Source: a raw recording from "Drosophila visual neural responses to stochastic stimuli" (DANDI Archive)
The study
The authors altered ion channel expression in single cell types of the fly's motion-detection circuit to ask how input timing sets the speed tuning of motion detection. Direction-selective T4 (light edges) and T5 (dark edges) cells compare signals from neighbouring points in space. T4 receives excitation from Mi1 and Tm3 and inhibition from Mi4 and the amacrine cell CT1.

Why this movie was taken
It is one recording of a collection covering manipulated flies and genetic controls, not chosen for its content, so it may be uneventful. Living female Drosophila, optic lobe, two-photon imaging (930 nm). T4 and T5 express GCaMP6f (brighter when calcium rises); Mi4 output is blocked by tetanus toxin. Left: fluorescence. Right: dF/F against each pixel's 25th percentile in this clip, -44.5% (black) to +796.3% (white), dim pixels damped. The clip covers 0 to 59.69 s in 195 frames, each averaging 4 raw frames (about 0.31 s, assuming 13 Hz; a header says 3 Hz), and is only the first 780 of 12762 raw frames. Visual stimuli were used, but their content and timing here are not stored. Scale unknown; no structures labelled. Already motion-corrected: black margins and jumps can remain. Stripes or uniform flicker are probably stray stimulus light. Bleaching is uncorrected.

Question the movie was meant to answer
Where and when, if at all, does T4/T5 calcium change during the session when Mi4 output is blocked?

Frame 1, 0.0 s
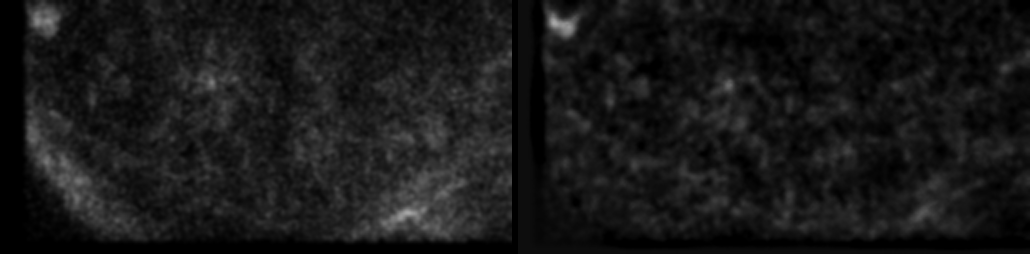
T4 and T5 turn small shifts of light across the eye into direction signals. From other work, T4 dendrites in the medulla read moving light edges, T5 dendrites in the lobula read dark edges, and both send axons to the lobula plate, where terminals preferring the same direction share a layer. In T4, Mi1 and Tm3 excite the centre of the receptive field while GABA-releasing Mi4 and CT1 inhibit an offset side, so motion in the null direction meets inhibition first. Here tetanus toxin stops Mi4's synaptic release. Losing that inhibition could alter T4's timing or selectivity, though CT1 may still supply some; T5 lacks major direct Mi4 input. GCaMP6f reports the resulting calcium, with both cell types mixed together.

At the start, most of the neuropil sits near its resting calcium: the labelled processes are faint and grainy, and dF/F is low nearly everywhere, including the close-up. Brighter bands along two margins probably hold denser labelled processes, since their dF/F is only slightly raised. One compact structure at the tissue edge is clearly above baseline, perhaps an active terminal or cell body, although its crescent-shaped dF/F could also come from residual movement. With no stimulus record, I cannot call it a visual response.

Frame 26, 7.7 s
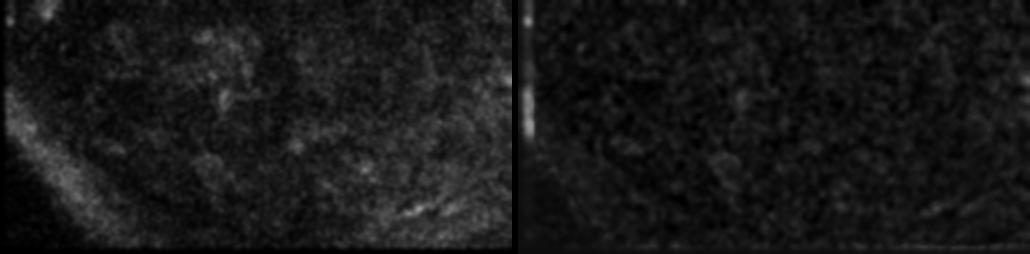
T4 and T5 probably give one brief, shared calcium rise as the recording opens, then rest. Mean fluorescence climbs by about 30% at 0.3 s, across most of the labelled tissue and most clearly in the fibre bundle beside the broad labelled region, and is back by 1.5 s. The area outside the tissue does not brighten, so stray light explains this poorly. Two other recordings of Mi4-blocked flies rise at the same moment, as an onset of the display could produce, although the start of scanning cannot be excluded.

From about 1.5 s dF/F stays low, with no sustained rise in any layer or group of terminals. The strong dF/F strip at the tissue's edge is labelled tissue moving into a formerly empty margin, not calcium entry. The compact edge structure is still bright in raw fluorescence, but its dF/F fell with the shift, so displacement explains it better than firing.

At 7.7 s a few small profiles and a thin process stand out slightly, by focus or weak calcium entry. Losing Mi4 output has not produced runaway activity here, perhaps because drive is weak or CT1 still inhibits T4.

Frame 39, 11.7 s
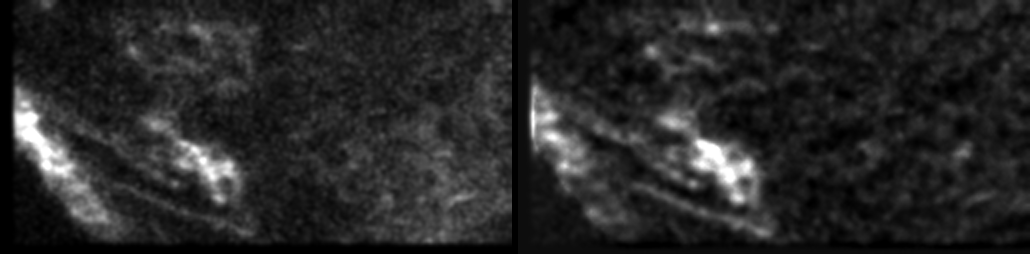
T4/T5 processes take up calcium one group after another here, the first strong response in the clip and probably a visual one. A weak rise across the tissue at 8.0 to 8.9 s, about 10%, fades by 9.8 s, and one small profile in the broad labelled region brightens around 10.2 s. Then at 11.1 s long thin neurites parallel to the diagonal marginal band light up, at 11.4 s the fine branches beside their tips join, and by 11.7 s a compact cluster there is far above baseline. The band brightens too, while the broad labelled region opposite has not yet joined.

Other recordings from this dataset, including a fly carrying only the Mi4 driver, show a bout at almost the same time, so a shared stimulus fits far better than spontaneous firing or brain movement. A moving edge would recruit neighbouring columns in this way. The tissue shifts slightly, but a quiet landmark in the neuropil keeps its outline, so a new focal plane is not the main cause. Light leaking in from outside the tissue is also rising, which suggests a light edge and mainly T4. Excitation can therefore still drive T4/T5 without Mi4 output.

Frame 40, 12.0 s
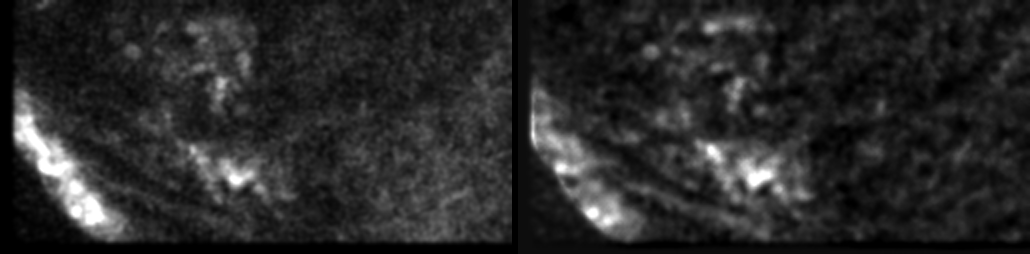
The T4/T5 response advances through the neuropil here, from the fine branches beside the band toward the broad labelled region. In about 0.3 s the compact cluster's brightest part moves on into its neighbours, short beaded profiles appear deeper in, and the thin neurites beside the marginal band fade. The band itself resolves into rounded, bright profiles.

GCaMP6f loses much of its signal in a few hundred milliseconds, so processes the edge has passed should dim while the next columns fill. Individual outlines are then redrawn because different cells are bright, with no need for a new focal plane. Tissue displacement is small and could contribute to details only.

In the lobula plate, neighbouring terminals represent neighbouring points in space, so an advancing front is what a moving edge should produce. The band could hold T4 dendrites or other dense labelled processes. The response is still moving, so nothing yet shows how losing Mi4 alters its timing.

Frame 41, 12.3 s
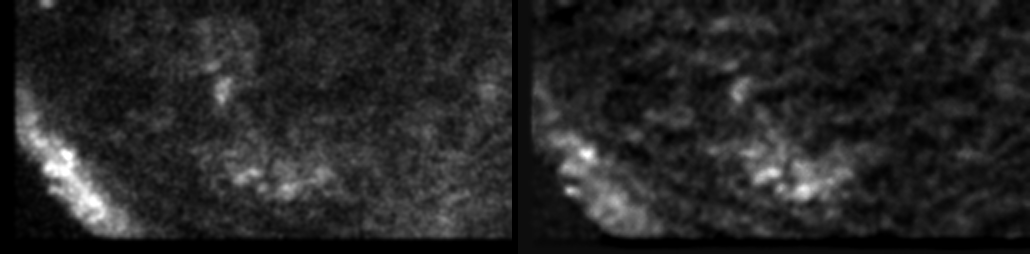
The T4/T5 response keeps moving toward the broad labelled region, and the cells it has passed are already losing calcium. The profile that was brightest at 12.0 s dims sharply and the one at the cluster's outer end, nearest the band, fades almost to background, while profiles on the side facing the broad region brighten. A small round profile between them stays in place and about as bright, so these are probably neighbouring terminals or branches changing at different times rather than one structure sliding past.

Falling calcium behind a rising front fits an edge crossing adjacent receptive fields. Peak signal is lower than in the frames before, as if the front were between strongly labelled groups. The tissue is displaced slightly along the band's axis, which may explain why the deeper beaded network fades unevenly.

The diagonal band stays bright, near its own peak, so it responds together with this part of the neuropil. Brief, local activation like this shows that T4/T5 signals can still end quickly without Mi4 output, though the edge moving on would end them anyway.

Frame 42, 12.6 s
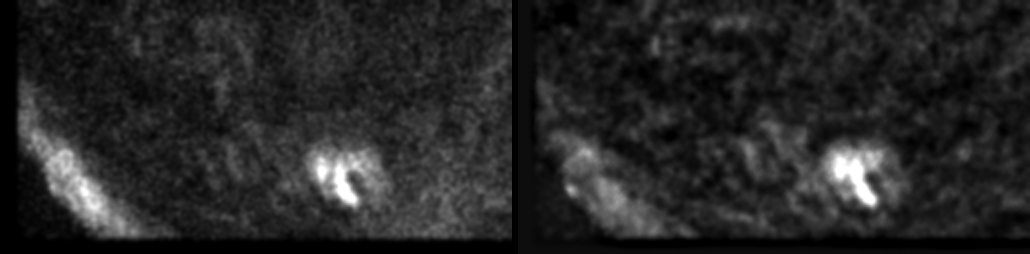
The T4/T5 response reaches the border of the broad labelled region and becomes intense there. Within about 0.3 s two short lobes joined to a stout stalk go from almost nothing to far above baseline, on the side of the earlier cluster away from the diagonal band, with a weaker neighbour alongside. The continuous outline suggests one neuron's arbor, or a few tightly packed terminals, depolarising and opening calcium channels.

The profiles lit at 12.3 s fade at the same time, so the front has moved on in the same direction it has followed since 11.1 s. A quiet landmark in the neuropil returns close to its resting appearance in this frame, which makes a large change of depth unlikely. The diagonal band keeps its place and begins to dim.

Such steady progress through neighbouring processes supports one edge crossing adjacent receptive fields in a single direction. These cells can clearly be strongly excited without Mi4 output, and they are still recruited in order, but one direction alone cannot show whether their tuning is altered.

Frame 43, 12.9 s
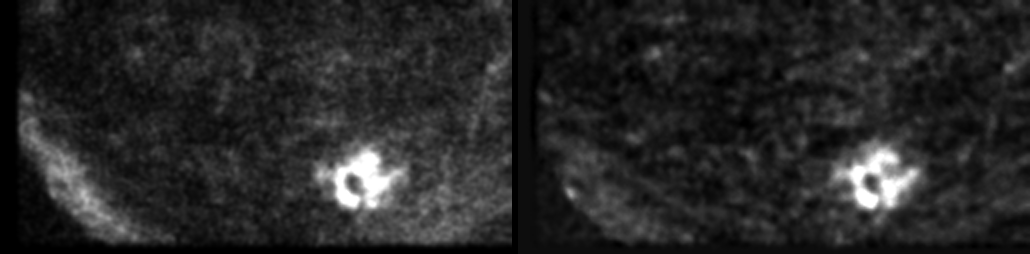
T4/T5 calcium spreads to the neighbours of the process that lit up at 12.6 s, as the moving front fills the next terminals or branches. The dark gap beside the stalk stays in almost the same place, and the profiles above it and on its far side, only weakly bright before, now approach the top of the dF/F range. With the former stalk side they nearly enclose the gap, and a short branch extends onward. The gap is probably an unlabelled process or trachea; a nucleus excluding GCaMP6f is less likely given the lobed surround.

The fixed gap and a quiet landmark that matches its resting outline argue against a moving focal plane here. The outer lobe fades and the stalk breaks up, which fits cells behind the front losing calcium first.

Separate profiles rising at slightly different times suggest several tightly packed terminals more than one neuron's arbor. This is the strongest moment so far, with much of one small territory active together while the rest of the neuropil stays near rest. Without Mi4 output the excitation therefore remains local.

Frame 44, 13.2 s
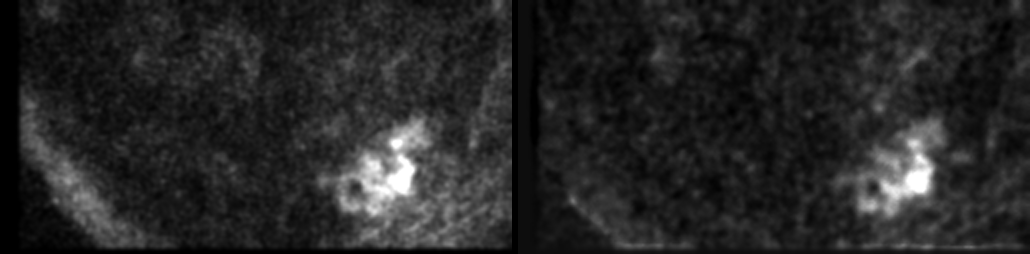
The T4/T5 response moves on again, from the profiles around the dark gap to neighbours farther from the diagonal band. The gap and the two lobes beneath it are still recognisable with only a small displacement, yet these profiles drop from near the top of the dF/F range to moderate levels. Such dimming in place is what calcium clearance looks like, and GCaMP6f can fall this far in about 0.3 s. Meanwhile a rounded profile swells where only a short branch lay at 12.9 s, and fainter processes appear beyond it.

Terminals or dendrites peaking one after another, in the same direction for about two seconds, fit an edge sweeping across their receptive fields. A quiet landmark in the neuropil matches its resting outline closely, so an oblique focal drift is a weak rival.

Cells behind the front recover within about half a second. Without Mi4 output, excitation thus still ends promptly once the edge has passed, possibly helped by CT1. An effect of silencing Mi4 on tuning cannot be judged from one pass.

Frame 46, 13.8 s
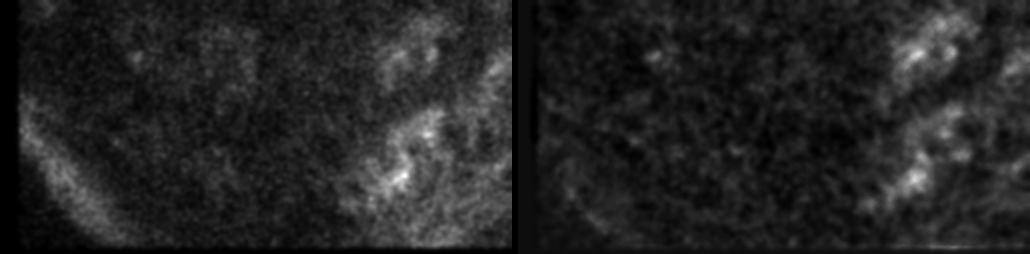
T4/T5 calcium falls in the first group of processes here while a second group, across a dim strip, becomes active. The brightest profile at 13.2 s is still near the top of the dF/F range at 13.5 s, joined to a process leading away from it, then fades to moderate levels in roughly the same place by 13.8 s, as calcium clearance would predict. The second group appears as one patch at 13.5 s and broadens into several profiles by 13.8 s, and signal also rises at the tissue's far margin.

This continues the advance that began beside the diagonal band at 11.1 s. The edge probably reaches receptive fields served by the far part of the neuropil, and two groups peak together because both lie at a similar stage of the map. The tissue moves little, and its quiet landmark is intact.

In about three seconds the response has crossed the imaged field, each site bright for roughly a second or less. Without Mi4 output strong T4/T5 signal stays local and orderly rather than running away, though that does not show normal inhibition.

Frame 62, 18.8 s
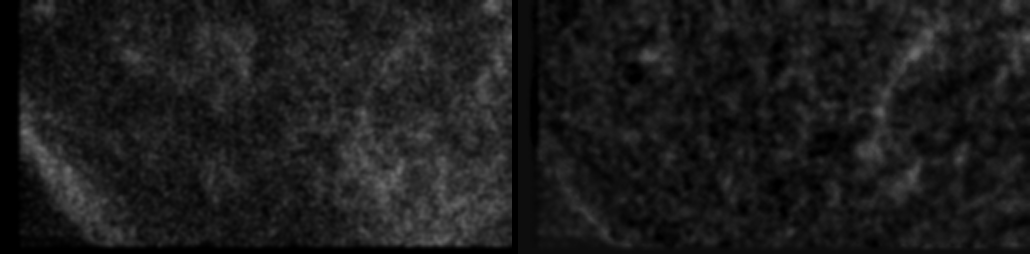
The T4/T5 response leaves the field here and calcium returns towards rest. By 14.8 s both bright groups are nearly gone while profiles at the far tissue margin are lit, which is the end of the advance rather than brain movement. At 17.2 s the group farther from the band still shows much the same two-part outline as at 13.8 s, with clearly lower dF/F, so its calcium has been cleared or buffered.

One compact profile in the other group behaves differently, brightening at 16.3 to 17.2 s and fading by 18.8 s, perhaps a terminal briefly reactivated. A thin curved process between the groups becomes visible and persists at low dF/F, a neurite with slow decay or one slightly better in focus.

The whole tissue stays a little brighter than before 11 s, but so does the area outside it, by about as much. This is stray light from a brighter screen, not lasting calcium, and supports a light edge having passed. Without Mi4 output, T4/T5 signal still recovers within seconds, helped by CT1 or simply by the end of drive.

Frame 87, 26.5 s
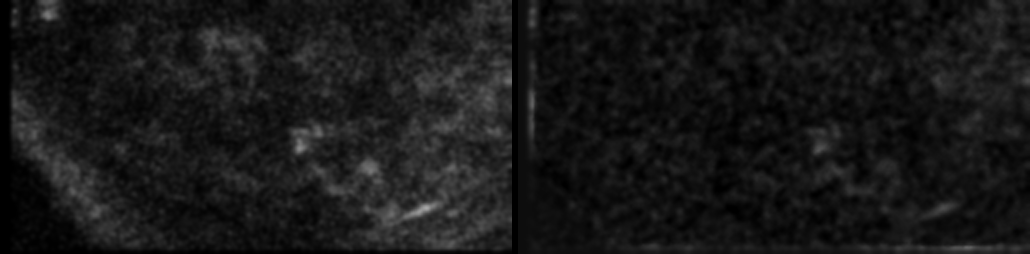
A second, weaker response crosses the T4/T5 processes here, in the same direction as the first. Signal stays low to 22.8 s, apart from a small profile rising briefly at 20.0 s. At 23.4 to 23.7 s two small profiles near the diagonal band light up, at 24.0 s several elongated processes beside it follow, at 25.2 s a compact group at the border of the broad labelled region becomes very bright, and by 25.8 s the active zone is near the far margin. One rounded profile in the compact group multiplies its signal about fourfold from 24.0 to 25.2 s and has largely recovered by 26.5 s, in nearly the same place.

Stray light outside the tissue falls back to its earlier low level during this pass, so this is probably a dark edge moving the same way as the light edge at 11 to 14 s, and mainly T5 responding. Other recordings in the dataset show a bout at the same time.

Part of the same tissue responds to both passes, as expected where T4 and T5 terminals with one preferred direction share a layer. T5 lacks major Mi4 input, so its response should be spared.

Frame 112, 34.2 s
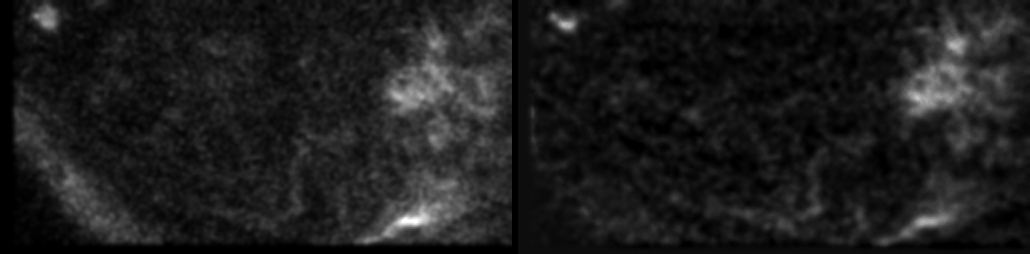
A new T4/T5 response begins at the opposite end of the field, after about seven seconds near rest. dF/F stays low through 32.9 s, although the stored picture jumps briefly at 31.4 s without any calcium change. At 33.5 s a patch lights up at the far tissue margin, at 33.8 s it widens, and by 34.2 s a broad, lacy patch lies nearer the middle, with a compact profile beside it. The dark gaps suggest many neighbouring dendrites or terminals filling together around unlabelled processes. A tapered process at the tissue margin brightens too, perhaps the fibre seen at 26.5 s.

The two earlier passes started beside the diagonal band and ended here; this one starts here, so the stimulus has probably reversed direction. Other recordings in the dataset respond at the same time. The diagonal band has not yet joined and keeps its brightness, which excludes a flash of stray light across the field.

The long quiet period, with stray light low, again argues against continuous runaway activity without Mi4 output. It does not show that tuning is normal.

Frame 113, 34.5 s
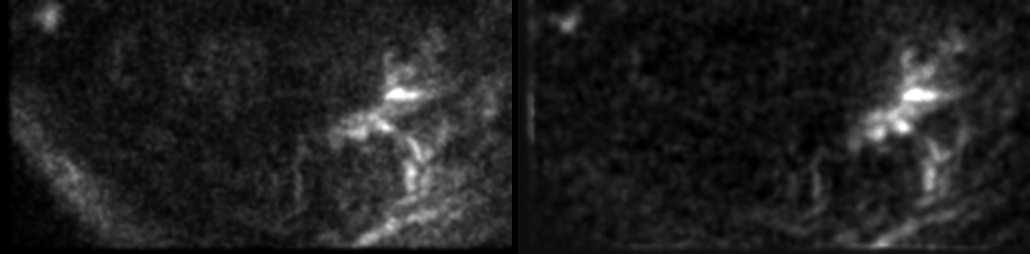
The T4/T5 response moves inward from the far margin, filling a sharply outlined set of branches. Within about 0.3 s the wide, lacy patch gives way to an elongated profile near the top of the dF/F range, smaller rounded profiles on the side toward the diagonal band, and thin forked neurites nearer the tissue margin. The tapered marginal process dims and separates into parallel strands.

The earlier patch fades as its neighbours nearer the band light up, which is what a returning edge would do as it crosses the next receptive fields. The winding neurite and the diagonal band barely move, so the change of outline comes mainly from different cells becoming active, with slight displacement adding to it.

The strip now active lies beside the one that responded at 11 to 14 s, deeper in the neuropil, rather than on it. Processes preferring the reversed direction would be expected in a neighbouring layer of the lobula plate, so this offset is a first hint of direction selectivity surviving without Mi4 output.

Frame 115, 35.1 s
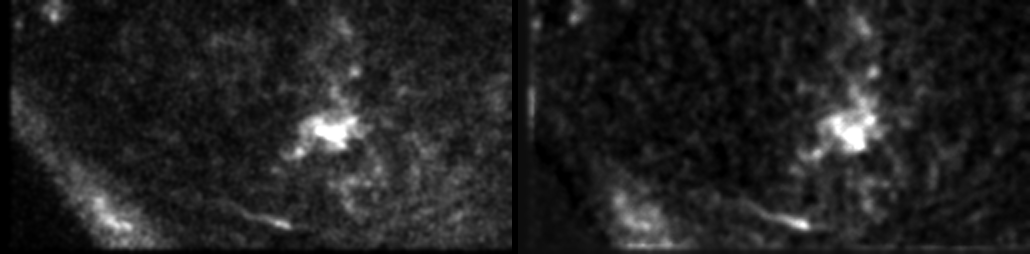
The strongest T4/T5 signal keeps moving away from the far margin and toward the diagonal band. At 34.8 s the elongated profile has dropped from near the top of the dF/F range to faint, while the rounded profiles on its inner side brighten. The forked neurites still lie in nearly the same place, so calcium is clearing from one group as its neighbours fill. By 35.1 s the rounded profiles have become one dense mass with a beaded string leading away, and the forked neurites are largely lost.

This is the reverse of the order at 12.3 to 13.5 s, when activity passed through this part of the field going the other way. An edge moving back across the eye would do this. Other recordings show the same reversal at this time, which an oblique sheet drifting through focus cannot explain.

The diagonal band's near end begins to brighten with new texture, although its outline hardly moves, and a tapered neurite beside it sharpens. They are probably being recruited in turn. Strong signal has now lasted over a second, but only because different cells take it over.

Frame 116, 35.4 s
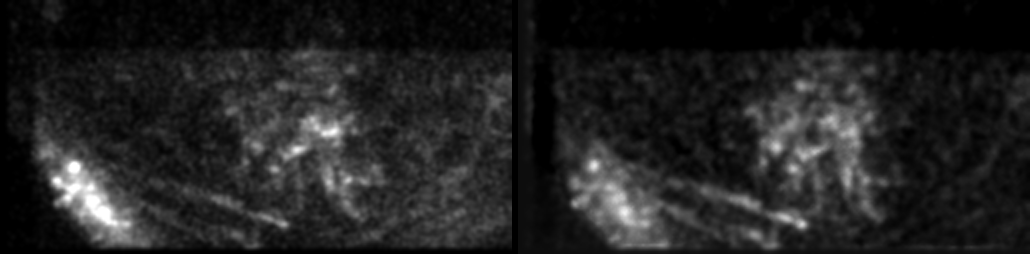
The T4/T5 response spreads over a wider territory as it nears the middle of the field. Within about 0.3 s the dense mass, near the top of the dF/F range at 35.1 s, gives way to a wider, dimmer lattice of fine profiles around dark gaps, with short branches running toward the tissue margin. The neurites beside the diagonal band brighten as several nearly parallel, straight processes, and the band itself brightens into rounded profiles, as it did at 12.0 s.

The large empty margin is where a jump in the stored picture was moved back and its lost part left black, so it does not measure brain movement. The labelled tissue itself is displaced only slightly from 35.1 s. Blending of positions within the averaged frame may still lower the peak and broaden the lattice, so its fine outline is unreliable.

The overall pattern still fits the returning edge: cells behind the front dim, and processes next in line, including those beside the band, take up calcium. Losing Mi4 output does not prevent this handover.

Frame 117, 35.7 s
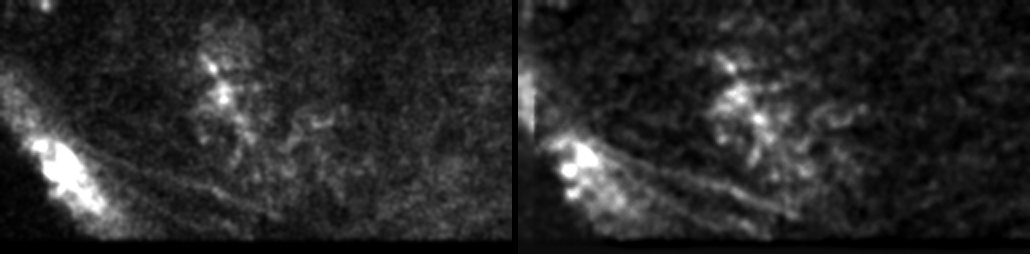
Calcium rises strongly in the diagonal band, probably in T4 dendrites. Three rounded profiles around a dark gap, already visible at 35.4 s, reappear displaced slightly along the band, and the innermost broadens to the top of the dF/F range. Raw fluorescence in the band is more than four times its resting level, so a low baseline at the tissue edge is not the explanation. The bright strip above the band is only tissue entering a formerly empty margin.

The band was similarly bright at 12.0 to 12.6 s but rose much less at 24 to 25 s, when the screen was probably darkening. Stray light outside the tissue is rising again now. A preference for light edges suggests dendrites of T4 in medulla layer 10, although cell bodies cannot be excluded.

Meanwhile the central lattice narrows into an oblique chain of profiles nearer the band, and the parallel neurites dim but remain recognisable. The tissue rebounds slightly from its position at 35.4 s, which redraws details. Without Mi4, the inhibition lost would fall on exactly such dendrites, yet their response remains brief and local so far.

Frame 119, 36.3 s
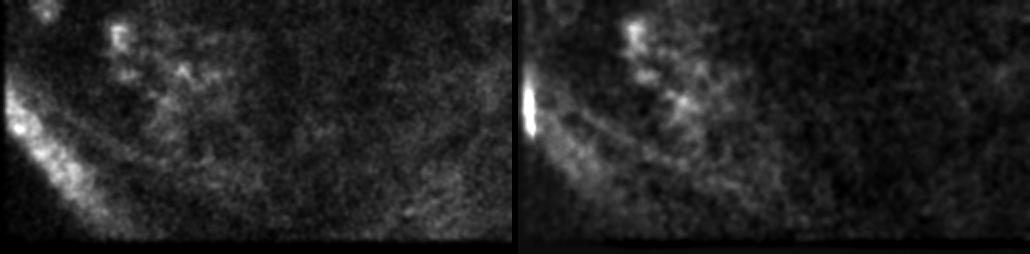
The T4/T5 response reaches the processes nearest the diagonal band and begins to end. The band's brightest profiles shrink by 36.0 s and are gone by 36.3 s, leaving an even, grainy band with almost the same outline and modest dF/F. A rise and fall within about a second, in a structure that keeps its place, is a GCaMP6f transient followed by clearance. The intense margin strip is still tissue filling a formerly empty edge.

In the central group, one oblique profile keeps its place at 36.0 s while its neighbours become separate rounded profiles around dark gaps, and by 36.3 s the strongest remaining profile is hooked and nearer the band. The layout changes because the front is still moving the way it has since 33.5 s, with minor displacement added.

The response has now crossed the field in under three seconds, about as fast as the pass at 11 to 14 s but in the opposite direction and along a neighbouring strip. The prompt decline again argues against runaway activity without Mi4 output.

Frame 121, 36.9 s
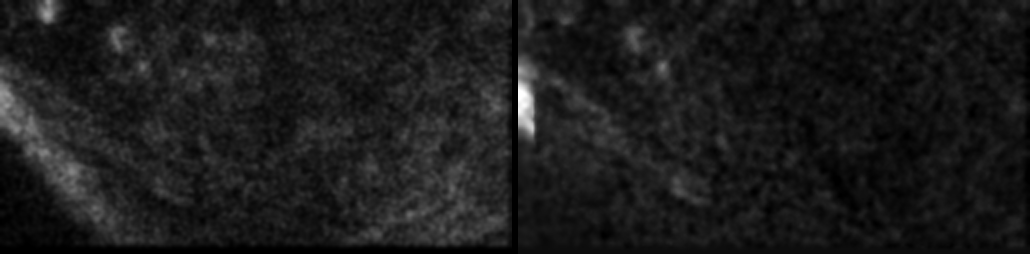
T4/T5 calcium returns most of the way to rest as the front leaves the field. The hooked profile, among the last to respond, keeps its place and becomes a clearer C around a small dark gap at 36.6 s, while its neighbours fade. By 36.9 s the C itself is much dimmer, with a similar outline and little sideways shift. GCaMP6f can decay over this time as calcium is pumped out or buffered, so this is clearance in place.

The diagonal band dims steadily and loses its bright points. A small round profile appears beside the C, the last faint sign of the pass. The compact edge structure stays bright and the broad labelled region opposite barely changes, arguing against a general loss of light. The intense margin strip is again displaced tissue.

The whole pass lasted about three seconds, and each group of cells about one. It ended without Mi4 output, because the edge moved on, with CT1 inhibition and simple clearance probably shortening the tail.

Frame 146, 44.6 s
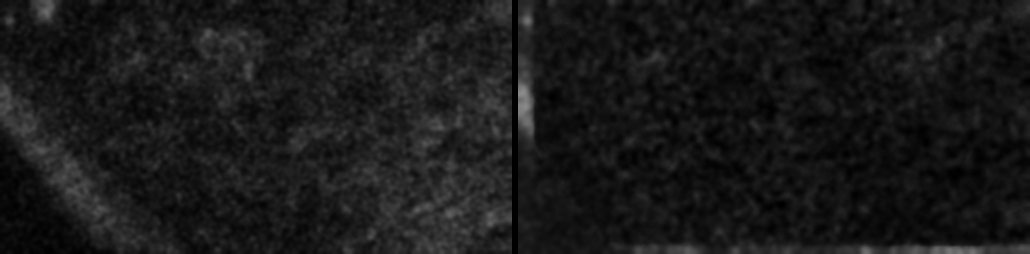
T4 and T5 settle back near resting calcium and mostly stay there. The C-shaped profile and the diagonal band's raised dF/F are gone by 38.2 s, completing the decline seen at 36.9 s.

The only interior candidate is a pair of small profiles that rises modestly at 39.4 s and is gone by 40.6 s. It could be a brief, weak transient in a few terminals or dendrites, or processes passing through focus. The compact edge structure's crescent of dF/F at 42.2 to 43.4 s comes with displacement, and the margin strips are again tissue entering empty edges.

The area outside the tissue stays brighter than before 33 s, as it did after the first strong pass, so the screen probably remains bright and unmoving. T4 and T5 respond to motion more than to steady light, and their quiet here fits that. Activity is episodic because the stimulus is: bouts came with changes in screen brightness and at the same times in other flies. A steady bright field does not hold calcium high, even with Mi4 output blocked.

